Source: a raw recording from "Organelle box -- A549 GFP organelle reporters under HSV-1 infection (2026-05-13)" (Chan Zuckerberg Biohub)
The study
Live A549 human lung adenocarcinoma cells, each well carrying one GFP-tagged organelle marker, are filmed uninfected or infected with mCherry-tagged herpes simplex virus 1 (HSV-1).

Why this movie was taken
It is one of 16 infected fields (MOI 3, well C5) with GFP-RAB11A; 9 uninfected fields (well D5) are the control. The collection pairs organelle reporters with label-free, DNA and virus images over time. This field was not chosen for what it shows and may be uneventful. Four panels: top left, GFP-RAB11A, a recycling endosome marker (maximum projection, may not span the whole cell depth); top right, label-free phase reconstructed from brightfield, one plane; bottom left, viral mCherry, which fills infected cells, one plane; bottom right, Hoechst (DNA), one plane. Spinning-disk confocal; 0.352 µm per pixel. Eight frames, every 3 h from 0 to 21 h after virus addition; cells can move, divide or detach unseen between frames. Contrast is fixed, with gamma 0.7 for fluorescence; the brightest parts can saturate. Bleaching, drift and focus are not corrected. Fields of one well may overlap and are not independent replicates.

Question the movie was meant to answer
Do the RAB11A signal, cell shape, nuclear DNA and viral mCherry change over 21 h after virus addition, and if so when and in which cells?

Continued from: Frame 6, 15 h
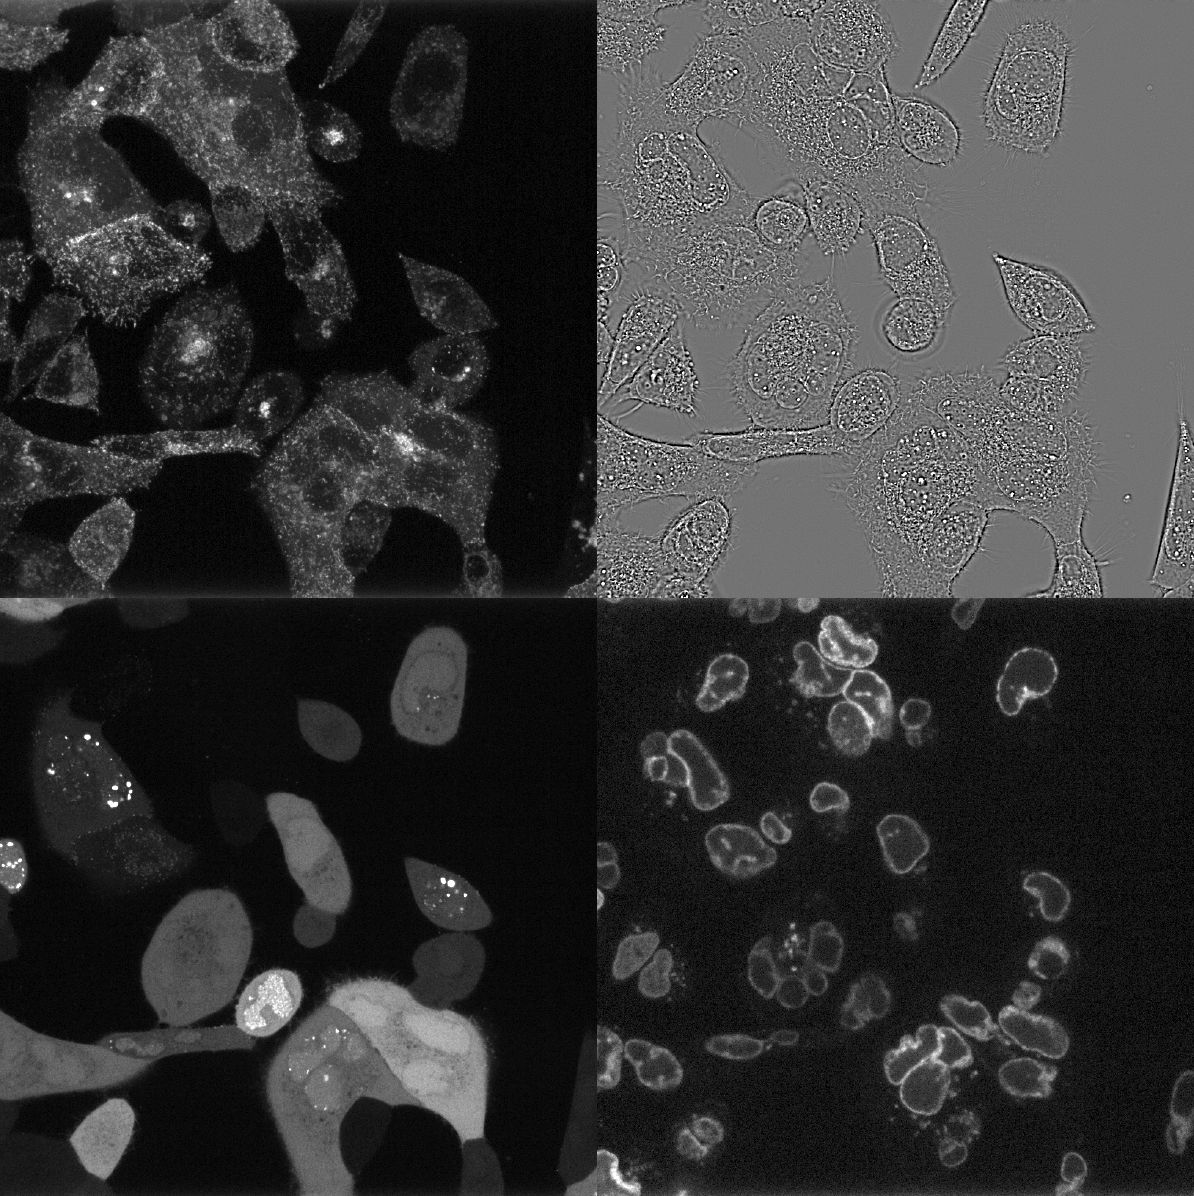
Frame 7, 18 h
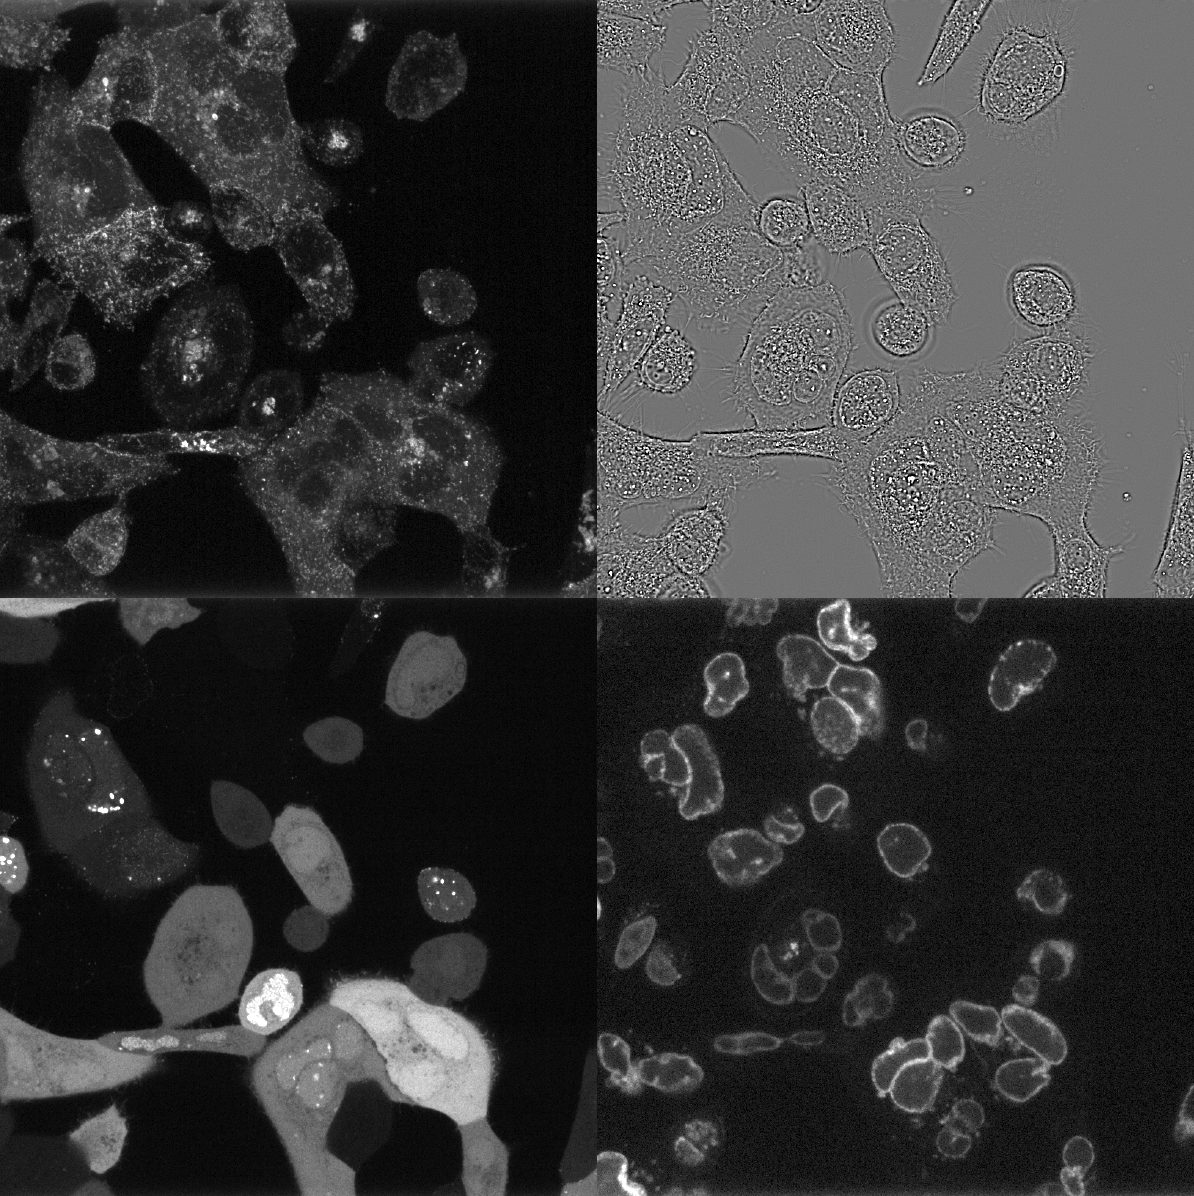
Viral gene expression keeps advancing cell by cell. The small cell beside the elongated central cell and the neighbour at the sheet's lower tail, both faint at 15 h, now have clear mCherry, the latter perhaps by late expression or leakage through a partial fusion. Granular mCherry intensifies over both nuclear profiles of the bridging spindle cell and appears over the nuclear area of a top-edge cell. This strengthens the case for a structured nuclear pool, possibly concentrated around replication or assembly sites. In the large upper-left cell, foci that lay scattered beside one nucleus now line up as a crescent, perhaps aggregates or viral material gathering at the envelope.

RAB11A responds in opposite directions. Puncta gather between the nuclear profiles of the spindle cell and stay gathered in the large oval cell, where organelle-shaped gaps in mCherry coincide with the cluster. A slender cell near the top newly packs its RAB11A into one dense mass as faint mCherry foci appear. In the cell below the triangular one, however, the compact RAB11A mass has broken into scattered puncta, so recycling membranes remain mobile.

The triangular cell has rounded, probably through lost adhesion and contraction, but its nucleus stays about the same size and only becomes rounder. The sheet's mCherry step persists, so its halves remain separate, and no cell clearly lyses.

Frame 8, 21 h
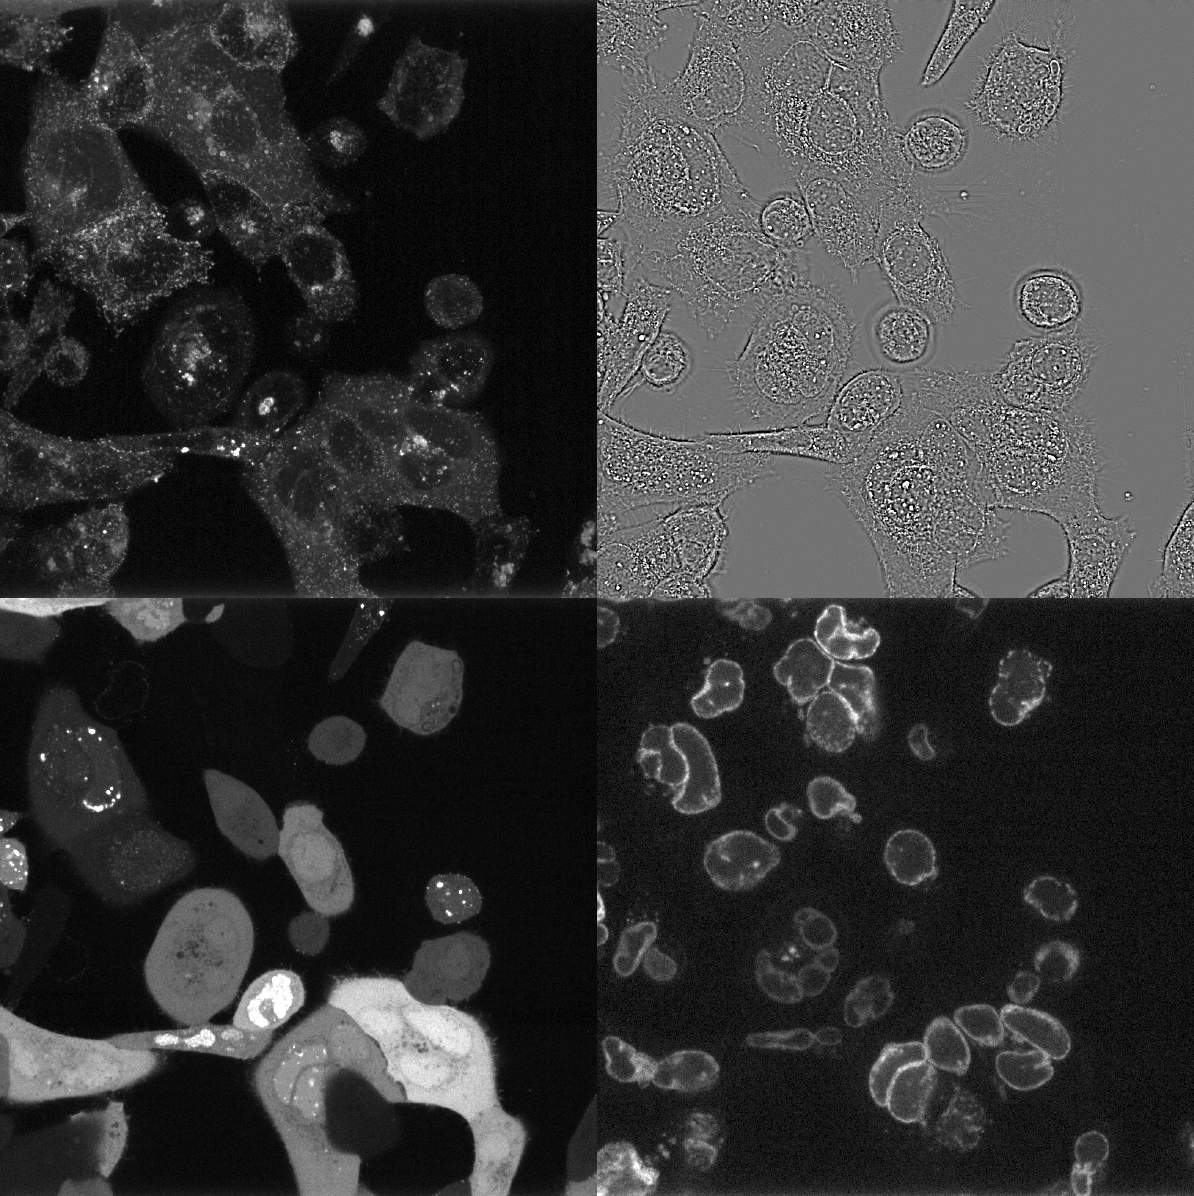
The infected cells are deepening existing phenotypes rather than entering a new phase. Granular mCherry strengthens over the nuclear area of the top-edge cell, and the three masses in the bridging spindle cell have brightened, so the structured nuclear pool persists. In the large upper-left cell, the crescent of mCherry foci along one nucleus remains. The slender cell near the top gains clearer mCherry around its compact RAB11A mass, and a faint mCherry outline now rings the nucleus of a nearly negative cell at the left.

Chromatin keeps reorganising: the isolated upper-right cell's DNA rim, already beaded at 18 h, is more broken up and its nuclear outline is indented. The faintly positive cell under the sheet again has speckled DNA, much as at 12 h after clearer outlines in between, so a shift in focus is a likely contributor.

RAB11A still has no single fate. Puncta partly regather in the cell below the once-triangular one, while that rounded cell loses its distinct puncta; spindle-cell puncta have coalesced toward one end. Much of the upper cluster remains mCherry-negative or barely above background, and no cell clearly lyses. Uninfected fields at this age are almost fully covered by spread cells with textured nuclei, so the rounding and chromatin rims belong to the infected well, whereas uneven RAB11A clustering is harder to assign.

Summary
RAB11A recycling endosomes return internalised membrane to the cell surface, while HSV-1 reprograms the nucleus and later draws on endocytic membranes for its envelope, with Rab5 and Rab11 among the Rab GTPases implicated (PMC8262985). At 0 h the A549 cells formed a spread, patchy sheet with juxtanuclear RAB11A clusters and peripheral puncta, and no mCherry; a few cells were already beaded. At 3 h mCherry was still absent, but more cells were beaded or compact. By 6 h three cells were mCherry-positive, two of them barely, and retraction was widespread, including in negative cells. From 9 h expression rose cell by cell, out of step, and strengthened to 21 h, although the earliest positive cell was brightest at 12-15 h and then faded in this plane. Nuclei shifted from textured DNA to rims around dim interiors, in a few cells at 6 h and commonly by 12-15 h, which fits replication compartments displacing chromatin. RAB11A compacted into central masses in some cells from 9 h, stayed scattered in others, and sometimes dispersed or regathered. Many cells rounded, several re-spread, and some formed apparently multinucleated compartments. No cell clearly lysed.

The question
Yes for mCherry, DNA and shape; only partly for RAB11A. mCherry was absent at 0-3 h and first seen at 6 h; clearly positive cells filled about 8% of the field at 9 h, 26% at 12 h and 40% at 21 h, though several cells stayed negative or nearly so. Rim-dominated nuclei rose from none at 0-3 h to about 8% at 6 h, a third at 12 h and 70% at 21 h (10-24 nuclei per frame), in both positive and negative cells; in two uninfected fields they never exceeded 4%. Shape changed early, mostly before detectable mCherry: the RAB11A-labelled area fell from 67% to 44% of the field, while in three uninfected fields it rose from 60-76% to 82-94%. Individual cells could re-spread. A second infected field showed the same retraction and rims, so both go with the infected well, although one well each cannot exclude well effects. RAB11A changes were real but uneven: compaction in the small cell beside the lower sheet (9-21 h), in a cell beside the upper sheet (12-21 h), between nuclei of the large oval cell (15-21 h) and in a slender top cell (18-21 h). Uninfected cells also have juxtanuclear clusters, and a simple count of dense clusters overlapped between infected and control fields, so an HSV-1 effect on RAB11A is not established. The 3 h gaps limit tracking, and bleaching and single-plane focus prevent reading intensity as amount.

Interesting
1. Chromatin rims without reporter. Much of the upper cluster has rimmed nuclei at 12-21 h with mCherry at or barely above background. Because uninfected nuclei stay textured, replication preceding detectable reporter is more likely than culture stress. Fairly sure of the pattern, moderately of the cause. Test: stain ICP4 and ICP8, with and without acyclovir.

2. mCherry is not always a simple fill. Two nearly negative cells show faint mCherry outlining the nucleus, one in the upper cluster at 18-21 h and one at the left, partial at 18 h and complete at 21 h; others have granular nuclear pools (one already at 9 h) or a crescent beside the nucleus. This could reflect the tagged product at the envelope or assembly sites, or aggregates. Fairly sure of the patterns. Test: lamin and capsid co-staining, z-stacks, and sequencing the reporter construct.

3. RAB11A gathers between clustered nuclei, with matching gaps in mCherry in the large oval cell. Grouped centrosomes may focus recycling membranes, perhaps at an assembly site. Moderately sure of the clustering, speculative on function. Test: pericentrin and glycoprotein staining, nocodazole, and RAB11A depletion with virus titres.

